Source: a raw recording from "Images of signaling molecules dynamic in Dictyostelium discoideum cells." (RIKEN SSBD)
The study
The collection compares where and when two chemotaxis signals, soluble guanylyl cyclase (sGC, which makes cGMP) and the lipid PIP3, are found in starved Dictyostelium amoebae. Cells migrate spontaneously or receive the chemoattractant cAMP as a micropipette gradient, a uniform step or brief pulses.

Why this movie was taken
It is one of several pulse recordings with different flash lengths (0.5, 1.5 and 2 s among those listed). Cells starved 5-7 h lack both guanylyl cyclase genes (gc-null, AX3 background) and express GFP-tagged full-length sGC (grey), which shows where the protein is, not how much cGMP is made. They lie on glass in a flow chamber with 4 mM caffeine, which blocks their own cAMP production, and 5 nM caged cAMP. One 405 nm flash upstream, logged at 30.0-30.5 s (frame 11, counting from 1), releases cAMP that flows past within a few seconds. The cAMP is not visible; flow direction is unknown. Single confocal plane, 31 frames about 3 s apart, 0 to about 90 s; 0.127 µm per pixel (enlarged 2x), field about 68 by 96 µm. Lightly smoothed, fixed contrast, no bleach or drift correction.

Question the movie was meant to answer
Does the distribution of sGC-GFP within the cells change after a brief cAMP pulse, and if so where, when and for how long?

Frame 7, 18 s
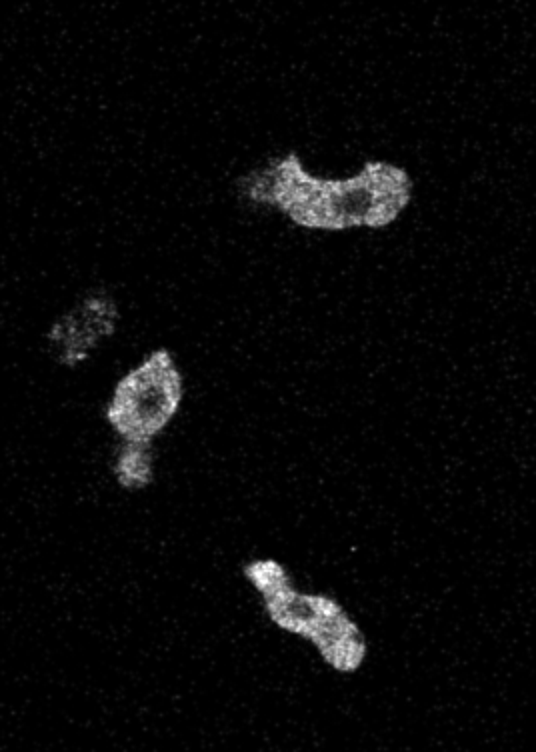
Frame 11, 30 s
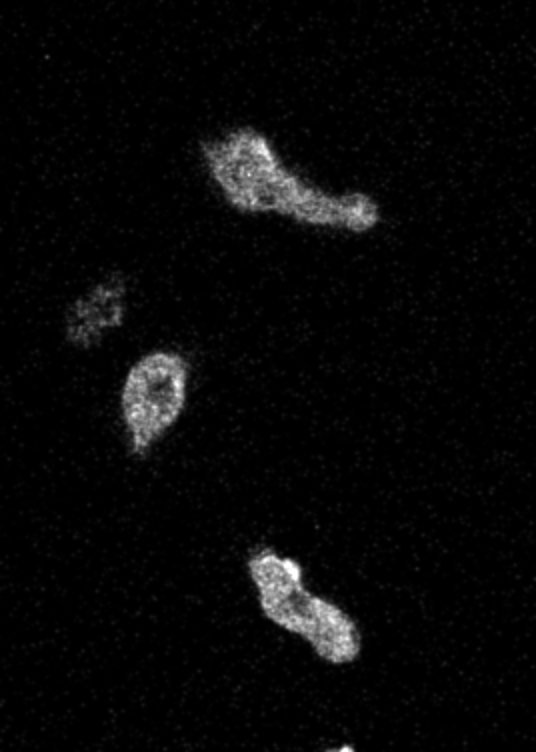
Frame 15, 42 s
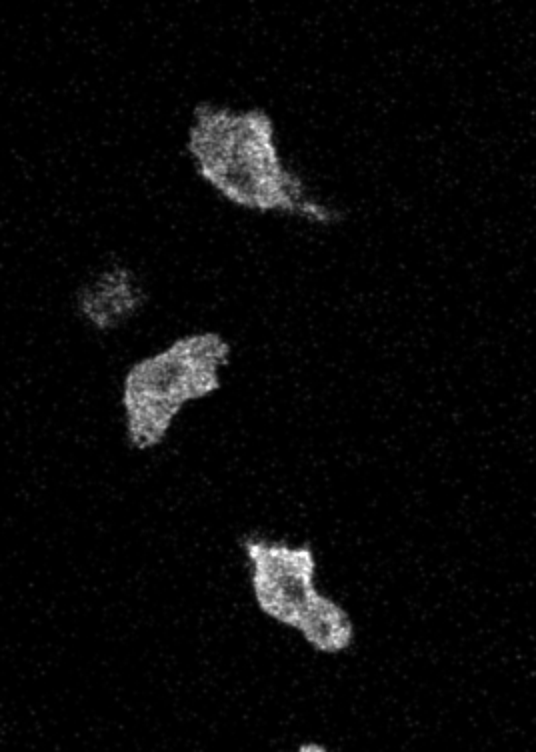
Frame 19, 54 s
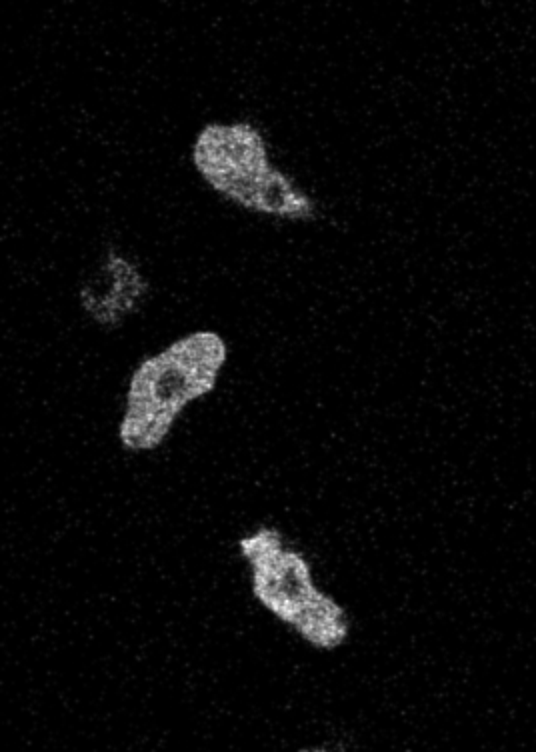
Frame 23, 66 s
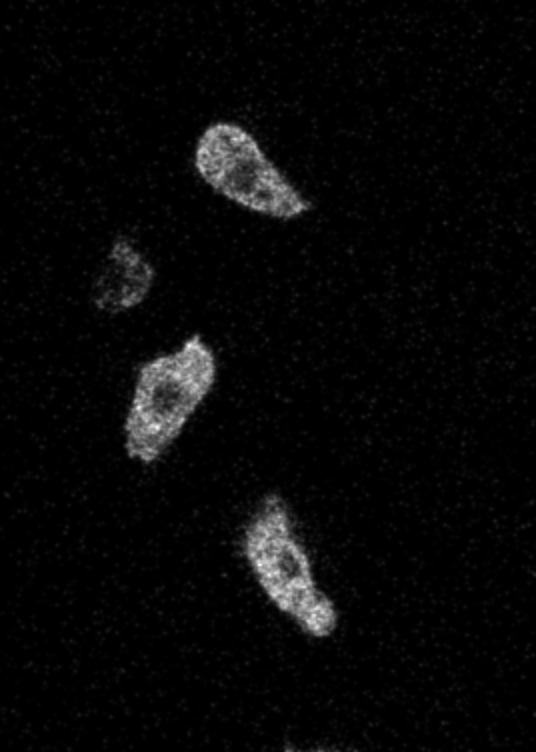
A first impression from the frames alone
The shared loss of cortical sGC after the pulse looks clearer than the gain: a brief stimulus may mainly trigger inhibition. Seen and measured in earlier notes: the sGC-lined share of the edge rises only modestly at 36-42 s, with no complete rim. It then falls to about a tenth by 48 s in all three cells and stays low to 54 s. Single frames before the flash reached similar gains in two cells, but a shared low did not stand out there. Established: adapting and excitable networks pair fast activation with slower inhibition. Inference: 0.5 s of cAMP may be close to threshold for whole-edge recruitment yet still engage a global brake (cGMP/GbpC or adaptation). Chance alignment of three cells is the main alternative.

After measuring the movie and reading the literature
Enzyme's edge contrast dips after a pulse
After a half-second attractant pulse, the cGMP-making enzyme stood out less than usual at the edge in 2 of 3 amoebae for about 9 seconds, but the third only returned to its earlier state, and nothing shows that the short pulse mainly caused inhibition.

What speaks against the claim comes first. The first reader proposed that a 0.5 s cAMP flash mainly triggers inhibition, because sGC left the edge of all three cells more clearly than it arrived. It falls below the pre-flash mean in 2 of 3 cells; the lowest only returns from 47% of its outline to 15-18%, above its baseline of 10%. No unflashed movie exists here to test chance directly. Allowing for where the window was chosen, neither the gain nor the low stands out in this movie (p=0.39 and 0.75). Which is clearer depends on the metric: gain 0.020 against loss 0.061 with a per-frame interior reference, but 0.049 against 0.021 with a fixed one.

What is seen: the three-cell mean rises to 36% at 39 s and is 8-11% at 48-54 s, as the reader said. In the uppermost and middle cells these are the lowest nine seconds of the movie, and their dip survives a fixed reference. The same measure detects the obvious rims after longer flashes (70-84%).

In the three other movies, 7 of 8 cells show low edge-to-interior contrast at the same frames, and treating movies as the units this is not chance (p=0.003). Contrast is not the same as absence, however. Interiors were brighter than before the flash in 9 of 11 cells, and with a fixed reference the low disappears in the other movies (0.91 of normal, p=0.27; 4 of 8 cells). Brighter interiors may be enzyme returning from the edge, or cells rounding and shifting in the single focal plane. A real fall below resting level at the edge is therefore unproven beyond the two cells here.

Longer flashes gave a contrast low at least as deep (0.41 of pre-flash, against 0.52), so inhibition is not a special mark of a brief pulse.

The likely account is ordinary: brief recruitment, then a quiet spell. The nearest paper opened, a review (PMC10933043), attributes to Tanabe et al. 2018, probably the source, an excitable sGC system with a 10-20 s refractory period; cGMP acting through GbpC is described as the delayed negative feedback. I could not open the 2018 paper. An undershoot of Ras activity after release from uniform cAMP is in PMC4272253. At most, a sub-baseline dip in sGC contrast is left as new.

Cause is untested. cGMP feedback, receptor adaptation, cAMP washout and a pause in pseudopods all fit at 3 s sampling. Unflashed controls, a volume marker, faster imaging and gbpC-null or catalytically dead sGC cells would separate them.

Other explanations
1. The first reader's claim that 0.5 s mainly triggers a global brake near threshold: about 5%. For: two cells with small mean rises and deep lows, robust to the reference. Against: the third cell gains without undershoot; scan-corrected p=0.75; longer flashes give a contrast low at least as deep (0.41x pre, against 0.52x here); one 0.5 s movie and no shorter or zero flash.
2. Contrast effect: a brighter interior from rounding, thickness or focus lowers the ratio without loss from the edge. About 35% as the main cause of the undershoot below baseline in the other movies (9 of 11 interiors brighter), and about 15% in this movie's two cells. Outside the response, occupancy and interior reference are strongly anticorrelated in 6 of 11 cells (r -0.61 to -0.75). A 70th-percentile reference does not exclude this, because it also varies by frame.
3. Chance alignment in this movie: about 30%; two cells, scan-corrected p=0.75.
4. Pseudopods pausing, so that patches disappear: about 30% as a contributor. Protruded area is small in several cells from 48 s; order cannot be resolved at 3 s.
5. cAMP washout undershoot as in basic LEGI: about 20% as a contributor; cAMP is not visible.
6. Ordinary aftermath of any patch: 17 spontaneous peaks give no whole-edge dip (0.98-1.24x), a weak test because those patches are local.

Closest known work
Nearest opened: PMC10933043 (review; passages). Same: sGC goes to the whole membrane on uniform cAMP, is excitable, is refractory for 10-20 s, and cGMP-GbpC feedback ends the response. Differs: no passage read describes sGC below the pre-pulse level.
PMC4272253 (Nakajima 2014; passages). Same: transient Ras undershoot below baseline in weakly starved cells with spontaneous patches. Differs: Ras, and release from prolonged uniform cAMP.
PMC8415421 (passages). Same: 2 s stimulus, 6-9 s peak, shut-off, secondary accumulation at 15-45 s. Differs: shear flow, Ras-binding marker.
PMC11988041 (passages): sGC at the anterior cortex; no pulse kinetics.
PMC545927 (Veltman 2005): not available, known only through reviews.
Left as new: at most a sub-baseline dip in sGC edge contrast after a pulse, which is not robust to the reference.

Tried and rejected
Not possible: unflashed control, gbpC-null or dead-sGC cells, volume marker, faster sampling.
Came out against: scan-corrected test in main (low p=0.75) and in other4 (0.45x, p=0.11); other3 was positive (0.20x, p=0.002). Fixed interior reference: low below pre in 6 of 11 cells, peak above pre in 6 of 11 (p=0.16), other movies 0.91x. In other3/150 the low is not below frames 10-12, and in 3 of 11 cells it is not below the lowest pre-flash window. The uppermost cell alone reads 0% at frame 22, so equally low values occur singly later.
Came out for: three thresholds and the median ratio per frame reference, five variants, movie-level shifts.
Not used as evidence: rise against undershoot rho -0.57, pre-flash level against undershoot rho 0.91 (shared terms, regression to the mean). Protrusion in other3 and other4 has early jumps of 38-81 µm2 that look like frame shifts.
Artefact of data handling: single confocal plane, so focus and shape can change edge contrast; light smoothing and gamma are fixed over time and cannot make a timed dip; bleaching is excluded by recovery; at most 135 pixels are saturated in any frame. All ten searches were used; a guessed id was unavailable in checks.

